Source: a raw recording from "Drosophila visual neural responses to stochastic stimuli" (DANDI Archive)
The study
The authors altered ion channel expression in single cell types of the fly motion-detection circuit, to ask how the timing of their signals bears on the speed tuning of motion detection. T4 (light edges) and T5 (dark edges) are direction-selective cells; Mi1 is one of the excitatory inputs to T4.

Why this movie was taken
It is one of many recordings, from a female that by its label (T4T5_GC6f_Mi1) is a genetic control: Mi1 driver, no manipulation. T4 and T5 in the optic lobe of the living fly express GCaMP6f (brighter when calcium rises), imaged by two-photon at 930 nm. Left: fluorescence, fixed contrast. Right: dF/F against each pixel's 25th percentile in this clip, -38.3% (black) to +479.4% (white), dim pixels damped. Only raw frames 1-780 of 12762 are shown, 4 averaged per frame: 195 frames, 0 to 59.69 s, assuming 13 Hz (a series header says 3 Hz, taken as an error). Lightly smoothed, enlarged 2x. Frames appear already motion-corrected, so black margins or jumps can occur; horizontal stripes or uniform flicker are probably stray stimulus light. Visual stimuli were used, but what was shown and when is not stored. Scale not recorded; the view may be rotated or mirrored; regions are not labelled.

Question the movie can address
Does calcium signal in the labelled neurons change during this minute, and if so where and when?

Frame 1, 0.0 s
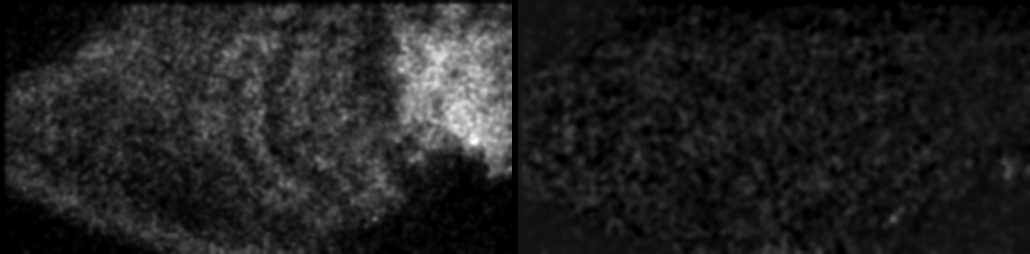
T4 and T5 neurons tell the fly which way things move, and at this first moment they are close to their resting calcium level. In other work, T4 dendrites in the medulla combine inputs from neighbouring points of the eye, including Mi1, which signals brightening, while T5 dendrites in the lobula do the same for darkening. Because those inputs differ in timing and sign, each cell responds best to one direction. Both types send axons to the lobula plate, where four layers each collect cells preferring one of four directions. Membrane channels help set that timing, and so probably the preferred speed; this Mi1-driver control shows the circuit unmanipulated.

GCaMP6f reveals a broad, dim neuropil crossed by faint curved bands, probably lobula plate layers filled with T4/T5 terminals, beside a much brighter mass that may be dendrites or packed cell bodies. That brightness need not mean activity, since indicator amount and density also set it. The dF/F map supports quiet: the neuropil shows only fine grain, without a layer or patch standing out, and the bright mass is equally flat apart from tiny specks near its edge. The test is whether particular layers or column-sized patches of terminals now raise their calcium.

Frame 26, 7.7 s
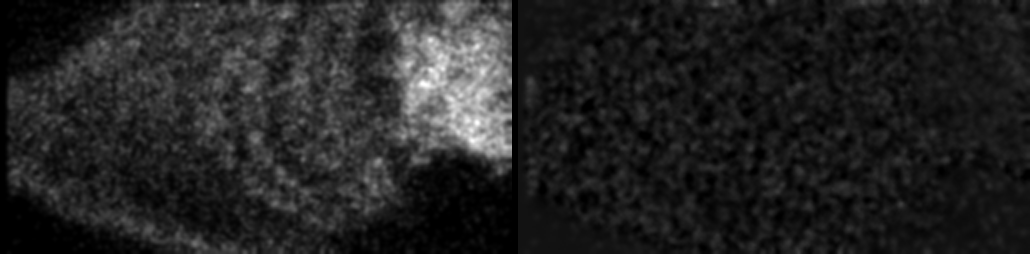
T4 and T5 are back near resting calcium at 7.7 s, after a brief change early in the interval that looks more like the brain shifting than the neurons responding. At about 1.2 s the curved neuropil bands sharpen and the dF/F map lights up along several of them. At the same moment a thin line flares along the lower border of the bright mass, where that mass moves into formerly dark space, while its interior stays nearly flat. Calcium entry would not be expected to trace a tissue border, so displacement, perhaps from muscle or breathing movements, probably brought denser neurites into the imaged plane.

A small calcium rise in the terminals cannot be ruled out, because the bands and the border changed together. Both fade over the next few seconds, and by 6.5 s the map is again fine grain. No layer or column-sized patch has sustained a response.

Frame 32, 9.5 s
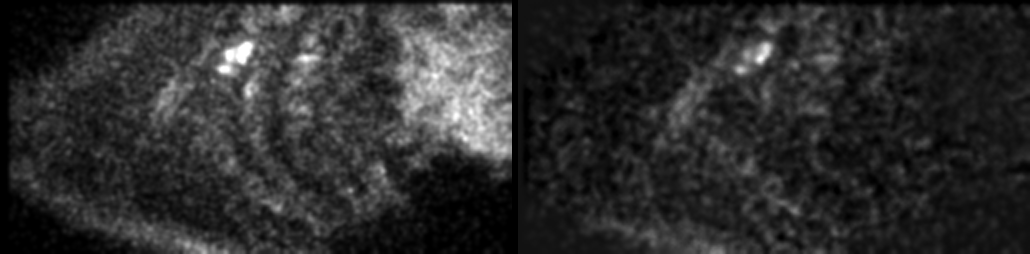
T4 and T5 terminals now respond: calcium rises in discrete patches of separate neuropil bands, the first convincing activity of the clip. Weak signal appears in the lower neuropil at about 8.6 s, then also in upper parts of two bands by 8.9 s. The patch nearer the bright mass is strongest around 9.2 s and then weakens, while the one in the band farther away keeps climbing to 9.5 s, joined by a streak among the fine straight neurites beyond the bands, probably T4/T5 axons. Because neighbouring patches follow different time courses, neither brain movement nor stray light explains them well. By 9.5 s the lower tissue border also nearly doubles in brightness at the end nearest the bands, while the tissue moves by much less than the border's own width, so this is probably calcium too.

Small patches fit the retinotopic map known in the lobula plate, each reporting motion or changing contrast in part of the visual field. The staggered timing probably reflects a stimulus crossing that map, or layers with different preferred directions; without the stimulus record these cannot be separated. The bright mass shows no matching rise.

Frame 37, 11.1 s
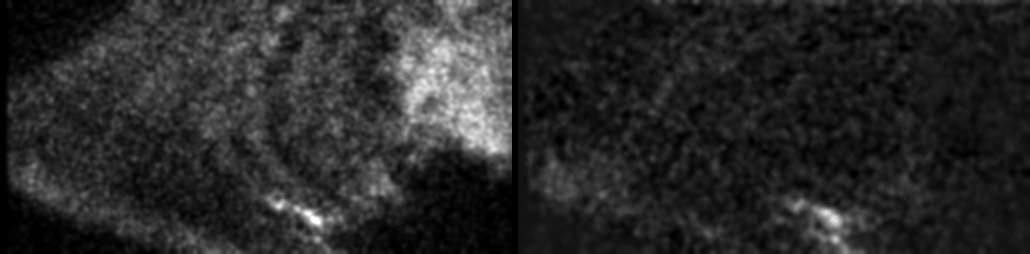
T4/T5 activity moves from one part of the neuropil to another: the upper terminals return toward rest, then a separate group at the lower end of the bands switches on. The strong upper patch weakens by 9.8 s and is essentially gone by 10.2 s, when a small spot farther up, at the edge of the imaged field, briefly peaks. The streak in the straight neurites outlasts them, thinning until 10.8 s. Meanwhile the rise in the lower border travels along it, from the end nearest the bands at 9.5 s toward the outer corner by 10.8 s, which displacement of the tissue would not produce; neurites along the border are evidently active in turn. At 11.1 s, lower terminals brighten sharply after only a hint one frame earlier, while the upper bands and bright mass stay flat.

The sub-second fade fits calcium being cleared once input stops, though GCaMP6f's own kinetics slow the visible decay. Given the retinotopic map, the cells now active probably view a different part of visual space. Whether one stimulus crossed the field or separate local stimuli appeared cannot be told from these frames.

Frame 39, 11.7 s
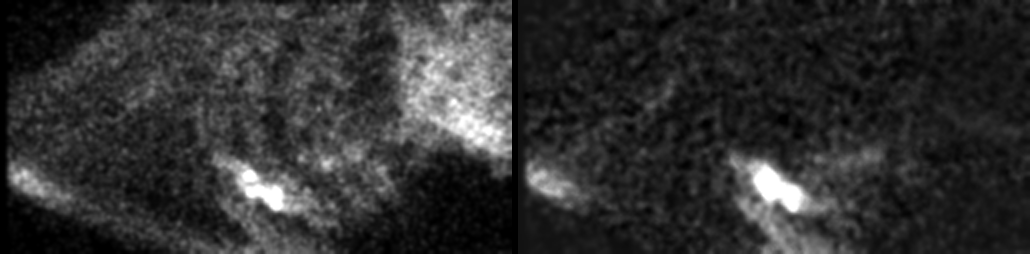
T4/T5 terminals at the lower end of the bands fire much harder, and the active site moves along the band. The terminals lit at 11.1 s dim as their neighbours farther up take over by 11.4 s. At 11.7 s the next stretch joins them, forming a paired patch whose dF/F reaches the top of the map's range, a rise of roughly fivefold or more.

This hand-over favours a stimulus moving through neighbouring receptive fields, which adjacent columns of the retinotopic map would report in turn, over one stationary stimulus. Sequential local flashes could look the same, but the tissue hardly shifts, so drift does not.

Weaker calcium signal also spreads into terminals around the patch and a faint streak nearer the bright mass. At the far outer corner the lower border brightens steadily, to about three times its resting level by 11.7 s, without moving. This strip faces the bands across the fine straight neurites, so it is probably a dendritic layer: T4 dendrites lie in medulla layer 10 and T5 dendrites in lobula layer 1 (PMC5997761). Which one is unknown. The upper bands stay near rest, so the terminal response remains local.

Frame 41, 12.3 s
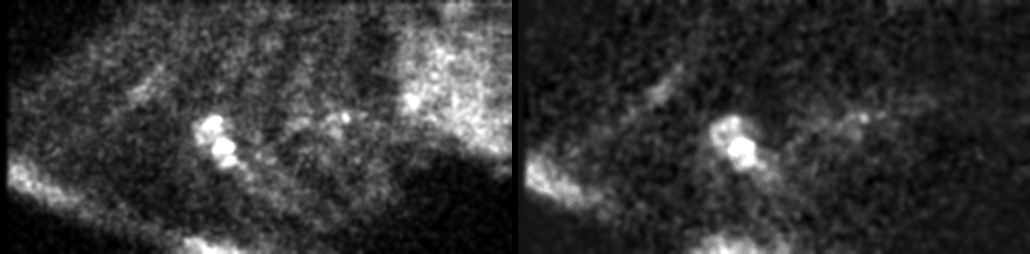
T4/T5 activity keeps travelling up the same neuropil band: at 12.0 s the leading terminals take over while those behind dim, and by 12.3 s a compact cluster of bright spots lies farther up, trailing only a weak tail. The bright mass barely moves while the active site shifts by about its own length, so tissue drift cannot account for this. Each group of terminals stays strongly active for only a few tenths of a second, as expected if a moving stimulus passes briefly through each small receptive field.

Other cells respond more weakly. The streak in the straight neurites beyond the bands, already faintly raised at 11.7 s, brightens steadily, and small spots flicker near the bright mass. One dominant band with weaker neighbours would fit layers with different preferred directions, but their identity is unknown. The outer corner stays bright, and the far end of the lower border now lights too while the tissue hardly moves, so these probable dendrites are active alongside the terminals.

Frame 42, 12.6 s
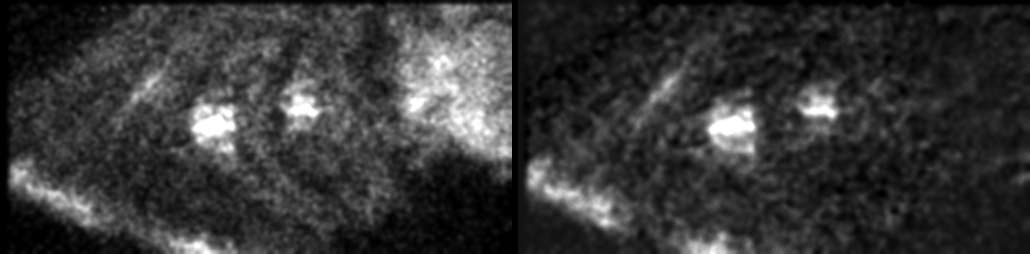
T4/T5 terminals in a second band now respond strongly, while activity in the first band passes to the cells ahead. In the first band, the terminals brightest at 12.3 s fade, the leading group beyond them rises to the top of the dF/F range, and the tail is nearly gone. Nearer the bright mass, weak scattered signal gives way within about 0.3 s to a compact, strong patch in a separate band. This weakens my picture of one dominant band: two populations are now strongly active together.

If these bands are different lobula plate layers, the patches could belong to cells viewing nearby parts of the visual field but preferring different directions, both driven by oblique or complex motion. Two separate stimuli could do the same. The streak in the straight neurites stays moderately active. Activity spreads inward along the lower border from the outer corner. The tissue does shift slightly downward now, but by far too little, and in the wrong direction, to explain the upward advance or the border's several-fold rise.

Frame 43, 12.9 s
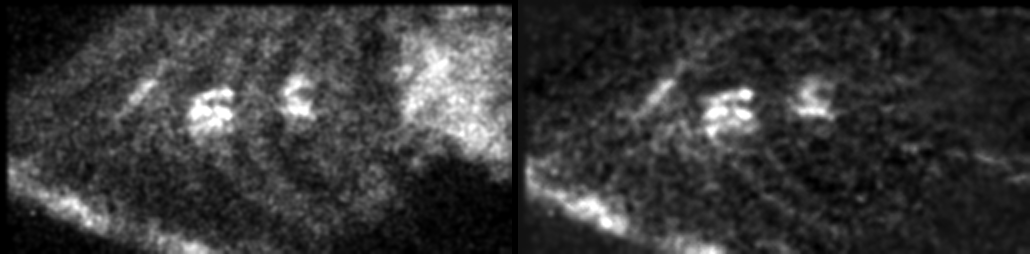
T4/T5 activity keeps advancing up the first band, now as separate hot spots rather than one solid patch. The terminals that formed the bright bar at 12.6 s have mostly dimmed, except at the outer end of the bar. Two spots just ahead, only moderately bright before, rise close to the top of the dF/F range, as does a third farther up that was barely visible. These spots brighten almost in place, so new terminals are being recruited, not carried there by tissue drift. They may be individual terminals or small column-like groups, but the scale is unknown.

In the band nearer the bright mass, the strong lower row weakens while signal extends upward from it. Both bands therefore shift the same way, which fits a shared moving stimulus better than unrelated ones, though it proves neither. The streak in the straight neurites peaks. A faint new line across the otherwise flat bright mass reflects slight displacement, but the lower border, now about four times its resting brightness midway along, has risen in place and far beyond what that shift could add.

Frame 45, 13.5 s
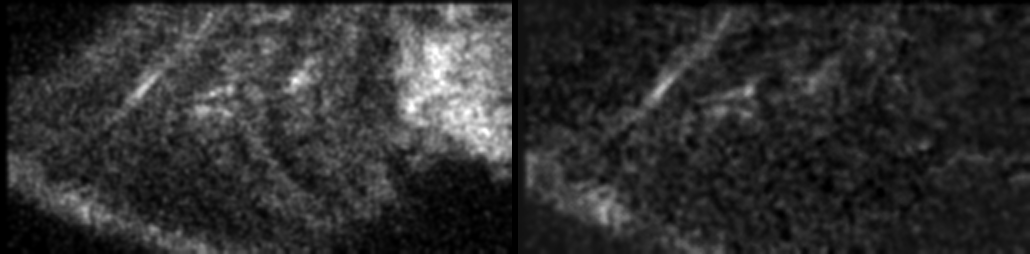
T4 and T5 terminals in the two strongly active bands now fall back toward rest, and the advance along the first band stops. The hot spots there fade in place, the rear ones first. The leading spot is still strong at 13.2 s but only a faint remnant by 13.5 s, and no terminals beyond it switch on. In the band nearer the bright mass, the lower row collapses by 13.2 s, leaving weak signal in its upper part. The drive has probably ended, either because the stimulus stopped, changed direction or left these receptive fields. The fade over roughly half a second fits calcium clearance plus GCaMP6f's own decay.

The straight neurites beyond the bands behave differently: their streak persists and lengthens upward into a thin, straight line. Its course outside the curved bands suggests an axon or small bundle active along its length, though slight displacement could also help reveal it. The lower border fades together with the terminals, as expected if the dendrites lose their drive at the same time.

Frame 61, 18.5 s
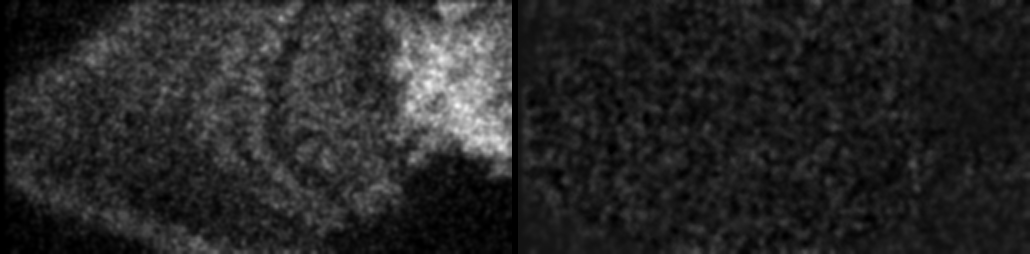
T4 and T5 terminals return to rest and stay there for several seconds, closing the burst of activity that began at about 8.6 s. The streak in the straight neurites, which outlasted the terminal bands, is gone by 14.5 s except for a faint spot, and by 15.1 s dF/F is fine grain everywhere. No layer or patch then stands out through 18.5 s, although the curved bands remain visible from their resting indicator.

Calcium has evidently been cleared, and the cells show no detectable afterdischarge or spontaneous firing. In other work T4 and T5 respond little without motion, so the visual drive to these receptive fields has probably stopped, or become ineffective at driving them.

The lower border and outer corner fade over the same second as the streak. That shared timing fits one set of cells switching off in both dendrites and axons.

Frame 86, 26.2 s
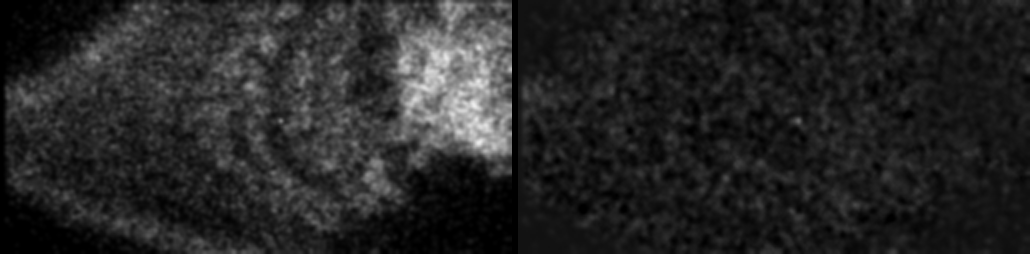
T4 and T5 terminals stay near rest for most of this stretch but respond weakly once: from about 23.4 s a faint rise climbs the same band as the strong run at 11.1 to 12.9 s, in the same direction and at a similar pace, reaching only about a tenth of its size. It is too weak to see easily at any one moment, but it is about six times the usual fluctuation along that path. Lone specks, such as those at 24.9 and 26.2 s, change place between moments and are probably detector noise.

The match in route, direction and pace suggests the same terminals were driven again, less effectively, perhaps by an edge of weaker contrast or of the opposite sign to the first.

At 24.0 to 24.6 s the outer end of the upper tissue border, which faces the lower border across the straight neurites, brightens by about half while the tissue hardly moves sideways. The lower border does not join in. This may be the other dendritic layer responding, but the signal lingers for seconds and a slow shift in depth could contribute. The lower edge of the bright mass retreats slightly.

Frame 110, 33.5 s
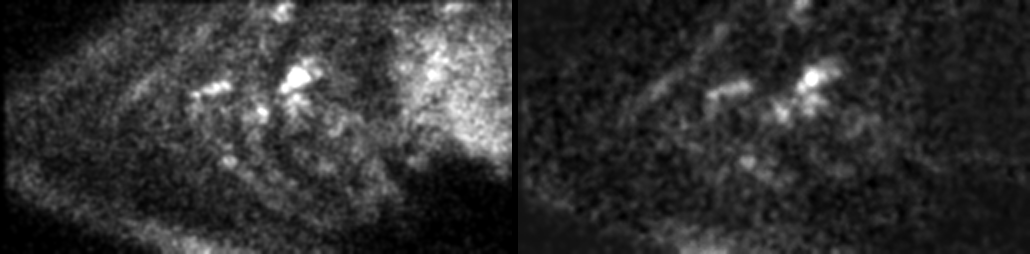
T4 and T5 terminals become strongly active again, after about 18 s with only a weak response: dF/F is still fine grain at 32.3 s, a faint streak appears in the straight neurites at 32.9 s, and by 33.2 s a patch lights the upper part of the band nearer the bright mass, with a weaker spot lower down and one at the top edge of the field. By 33.5 s that patch is stronger and a short bar has joined in the band farther out.

The arrangement resembles the upper patches, streak and top spot of 9.5 to 10.2 s, so a similar stimulus has probably returned to much the same receptive fields. Quiet terminals evidently stayed responsive.

The lower border begins to brighten alongside the terminals while the tissue hardly moves. This recurrence fits real activity there, probably in dendrites feeding these terminals. The bright mass shows no clear rise, so any calcium change there is undetected.

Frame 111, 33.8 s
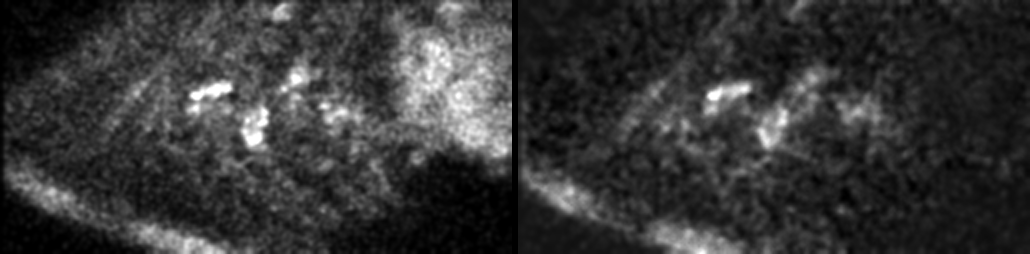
T4/T5 activity passes to different terminals within about 0.3 s. The upper patch nearer the bright mass, strongest at 33.5 s, drops to a few moderate spots. Terminals below and outward from it, previously a weak spot, form a strong V-shaped cluster, and a fainter group switches on closer to the bright mass. The short bar in the band farther out brightens without moving, so tissue drift cannot explain the hand-over.

As before, brief staggered responses fit motion or contrast change crossing small, neighbouring receptive fields. The shift is downward, opposite to the advance at 11.4 to 12.9 s, perhaps because the stimulus moves differently; two moments cannot establish a direction, and the V lies in the band between the bar and the upper patch. The bar's growing signal suggests its cells have a different preference or later drive.

The top spot and a small lower spot fade, while the streak in the straight neurites persists, more diffuse. The lower border brightens strongly out to the outer corner, with almost no movement of the tissue, so its neurites are active too.

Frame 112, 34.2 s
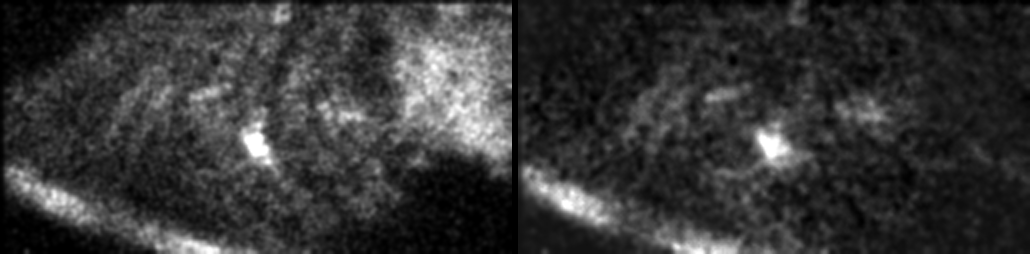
T4/T5 activity now concentrates in one compact group of terminals, while the groups active before it go quiet. The lower part of the V-shaped cluster fills in and reaches the top of the dF/F range, as the spots above it, leading back to the patch of 33.5 s, fade almost to rest. This continues the downward hand-over, but by only a small step: largely the same terminals are driven harder, with a few recruited just below and toward the bright mass. The stimulus probably now sits squarely in their receptive fields, although GCaMP6f's slow rise could also delay the peak.

The bar in the next band fades in place, so its cells had a brief response of their own. The group nearer the bright mass holds a moderate level, and the streak beyond the bands spreads into faint parallel lines, as a set of neighbouring axons would. Such different time courses fit populations with different receptive fields or preferred directions.

The lower border peaks along most of its length, up to about three times its resting brightness midway along, and keeps its position while the tissue moves only slightly. This is better explained by dendrites at the height of their drive than by displacement.

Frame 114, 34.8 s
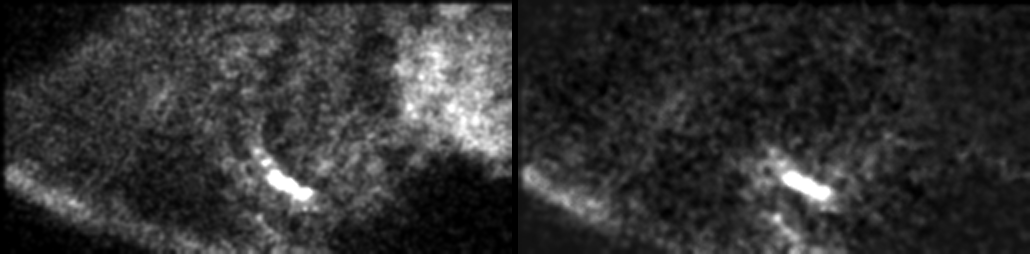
T4/T5 activity now travels steadily down one curved band of terminals. By 34.5 s the compact group has lengthened into a bar with a weaker spot at its leading tip. By 34.8 s the rear terminals have dropped to a few moderate spots, while those at the tip reach the top of the dF/F range, curving toward the bright mass. The mass hardly moves, so new terminals are being recruited.

With several hand-overs in a row, the downward direction I held back on is now well supported, opposite to the earlier advance. It also runs in a different band: at equal heights it lies one band nearer the bright mass than the climb of 11.1 to 12.9 s, and the two active strips overlap little. In the lobula plate, layers 1 to 4 represent front-to-back, back-to-front, upward and downward motion (PMC5997761), so layers 1 and 2, or 3 and 4, are neighbours with opposite preferences. Adjacent bands carrying opposite runs are what a reversed stimulus would produce; which pair is unknown.

A thin streak below the bar appears at 34.5 s and shrinks to its upper end, perhaps axons briefly active. The other groups return toward rest. The lower border begins to fade while the bar stays strong, so its dendrites may serve other cells or lose their drive earlier.

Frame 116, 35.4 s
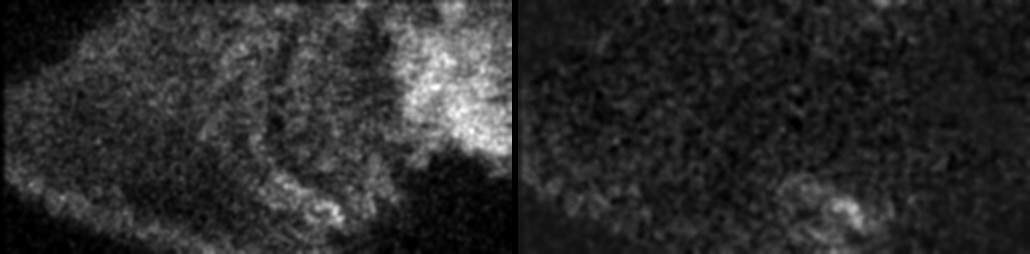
T4/T5 activity makes one last advance down the band, then collapses. At 35.1 s the bar's rear terminals dim while new ones beyond the previous tip light up as separate hot spots, the leading one brightest, close to the lower end of the neuropil. By 35.4 s the bar has fallen to a faint haze, with only a moderate patch near that leading spot, and no terminals farther on switch on. The last cells recruited are the last to fade, as expected if the drive crossed their receptive fields in sequence and then left them or stopped. The band may also simply run out of the imaged plane there.

So large a drop within about 0.3 s is quick for calcium clearance plus GCaMP6f decay, so a small change of focus may add to it, although the tissue barely shifts sideways. The streak below spreads into a weak, diffuse patch. The lower border returns almost to baseline along with the terminals, consistent with dendrites and terminals losing their drive within the same second.

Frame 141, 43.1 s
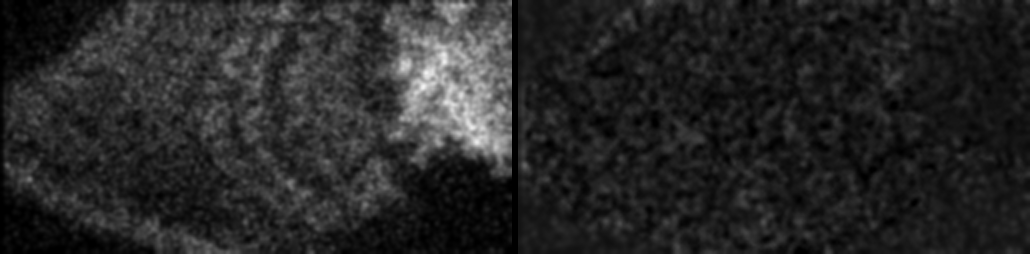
T4 and T5 terminals respond once more, at the opposite, upper end of the neuropil, before the population falls quiet. The lower activity ends with a faint bar at the very end of the neuropil at 35.7 s. From 36.6 s two spots with a short upward tail are active in the band nearer the bright mass, beside a weaker patch in a band farther out. The drive therefore did not end at 35.4 s, as I suggested it might; it left those receptive fields or began elsewhere.

The paired patches lie at similar positions along their bands, so they probably belong to cells viewing neighbouring visual space but preferring different directions. Much the same spots stay active without a break, peaking at about 37.2 s and fading until about 38.2 s. Unlike the travelling runs, this response stays in place for over a second, so a slower or lingering stimulus is more likely than a fast one.

By 38.8 s calcium is back near rest, and no patch reappears through 43.1 s. As after the first burst, no detectable afterdischarge follows, which again suggests that effective visual drive has stopped.

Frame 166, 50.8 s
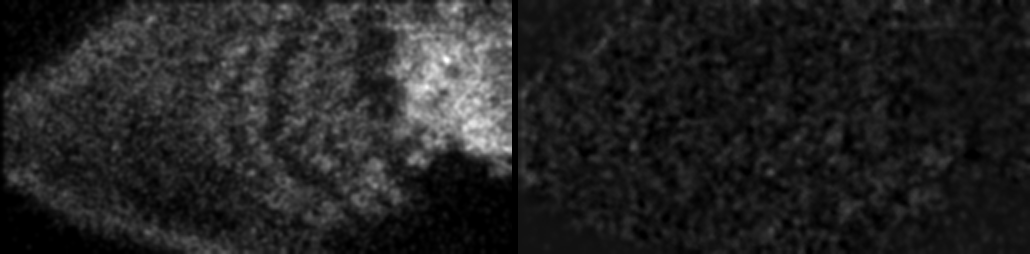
T4 and T5 terminals respond weakly once in this stretch: from about 45.8 s a faint rise runs down the band that carried the strong descent of 33.5 to 35.1 s, in the same direction and at a similar pace, and fades after about 47.4 s. It is clearest at 46.8 s as a small patch midway along the band. Its size is only about a tenth of the earlier run's, but it stands roughly ten times above the usual fluctuation along that path, and the tissue moves too little to explain a travelling signal.

The upper tissue border brightens at the same time, first some way along it at about 46.0 s and then at its outer end at 46.8 s, while the lower border stays dim. A signal that travels along a border is unlikely to be displacement alone; it may be the second dendritic layer, responding to an edge of the opposite sign from the one that drove the strong runs.

By 50.8 s the bands are again near rest, with faint mottling and a thin line at tissue edges that suggest slight displacement. The bright mass changes only in grain.

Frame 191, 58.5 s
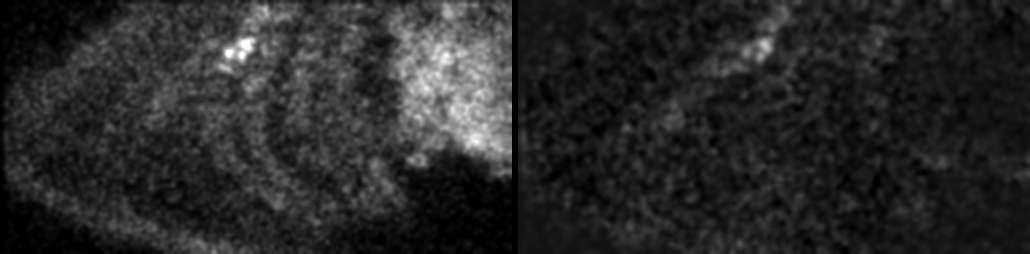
T4 and T5 terminals switch on strongly for a third time. After quiet through 57.2 s, a weak spot appears at the lower end of the neuropil at 57.5 s, faint signal reaches upper parts of the bands at 57.8 s, and by 58.2 to 58.5 s calcium is up in a tight cluster of bright spots in the upper neuropil. A fainter streak runs from it to the top of the field and outward along the neuropil, and the band nearer the bright mass shows at most a weak rise. The surrounding bands hardly move, so displacement would not readily explain the cluster.

This opening repeats that of the first burst, weak lower signal and then upper patches, about 49 s later. The second burst began at about 33 s, close to midway, so strong bursts come roughly 24.5 s apart, with a weak run near the middle of each gap. That regularity suggests a repeating stimulus rather than spontaneous firing, though three onsets and no stimulus record cannot prove it.

Before this, a small spot at the bright mass's lower edge strengthens slowly until 54.8 s and then weakens while the terminals stay quiet. It is probably tissue moving into the plane, but a locally active neurite is possible.

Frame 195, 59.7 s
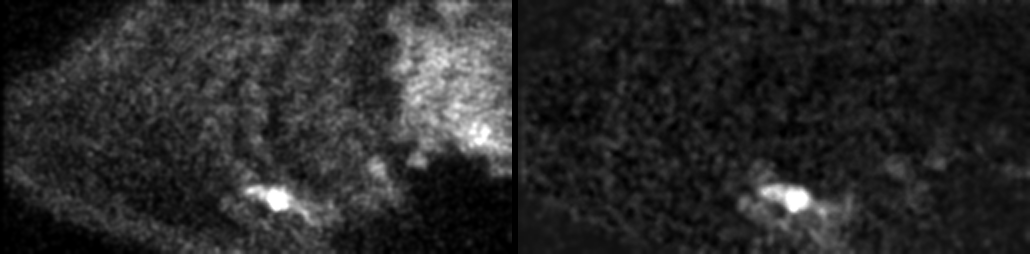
T4/T5 activity passes from the upper to the lower end of the neuropil, much as it did in the first burst. The upper cluster weakens by 58.8 s and is gone by 59.1 s, when only a faint hint of signal appears at the lower end. By 59.4 s a group of lower terminals is clearly active, and at 59.7 s these dim as neighbours farther up and outward take over. Calcium there reaches the top of the dF/F range within about 0.3 s. The neuropil and bright mass shift little, so new terminals are probably being recruited, although slight movement may sharpen the hand-over.

The same order and similar places as at 9.5 to 11.7 s, about 48 s earlier, strengthen the case for a repeating stimulus. The second burst instead ran downward, so opposite motion directions may alternate, but this remains a guess without the stimulus record. The clip ends mid-response, before showing whether activity travels up the band again.

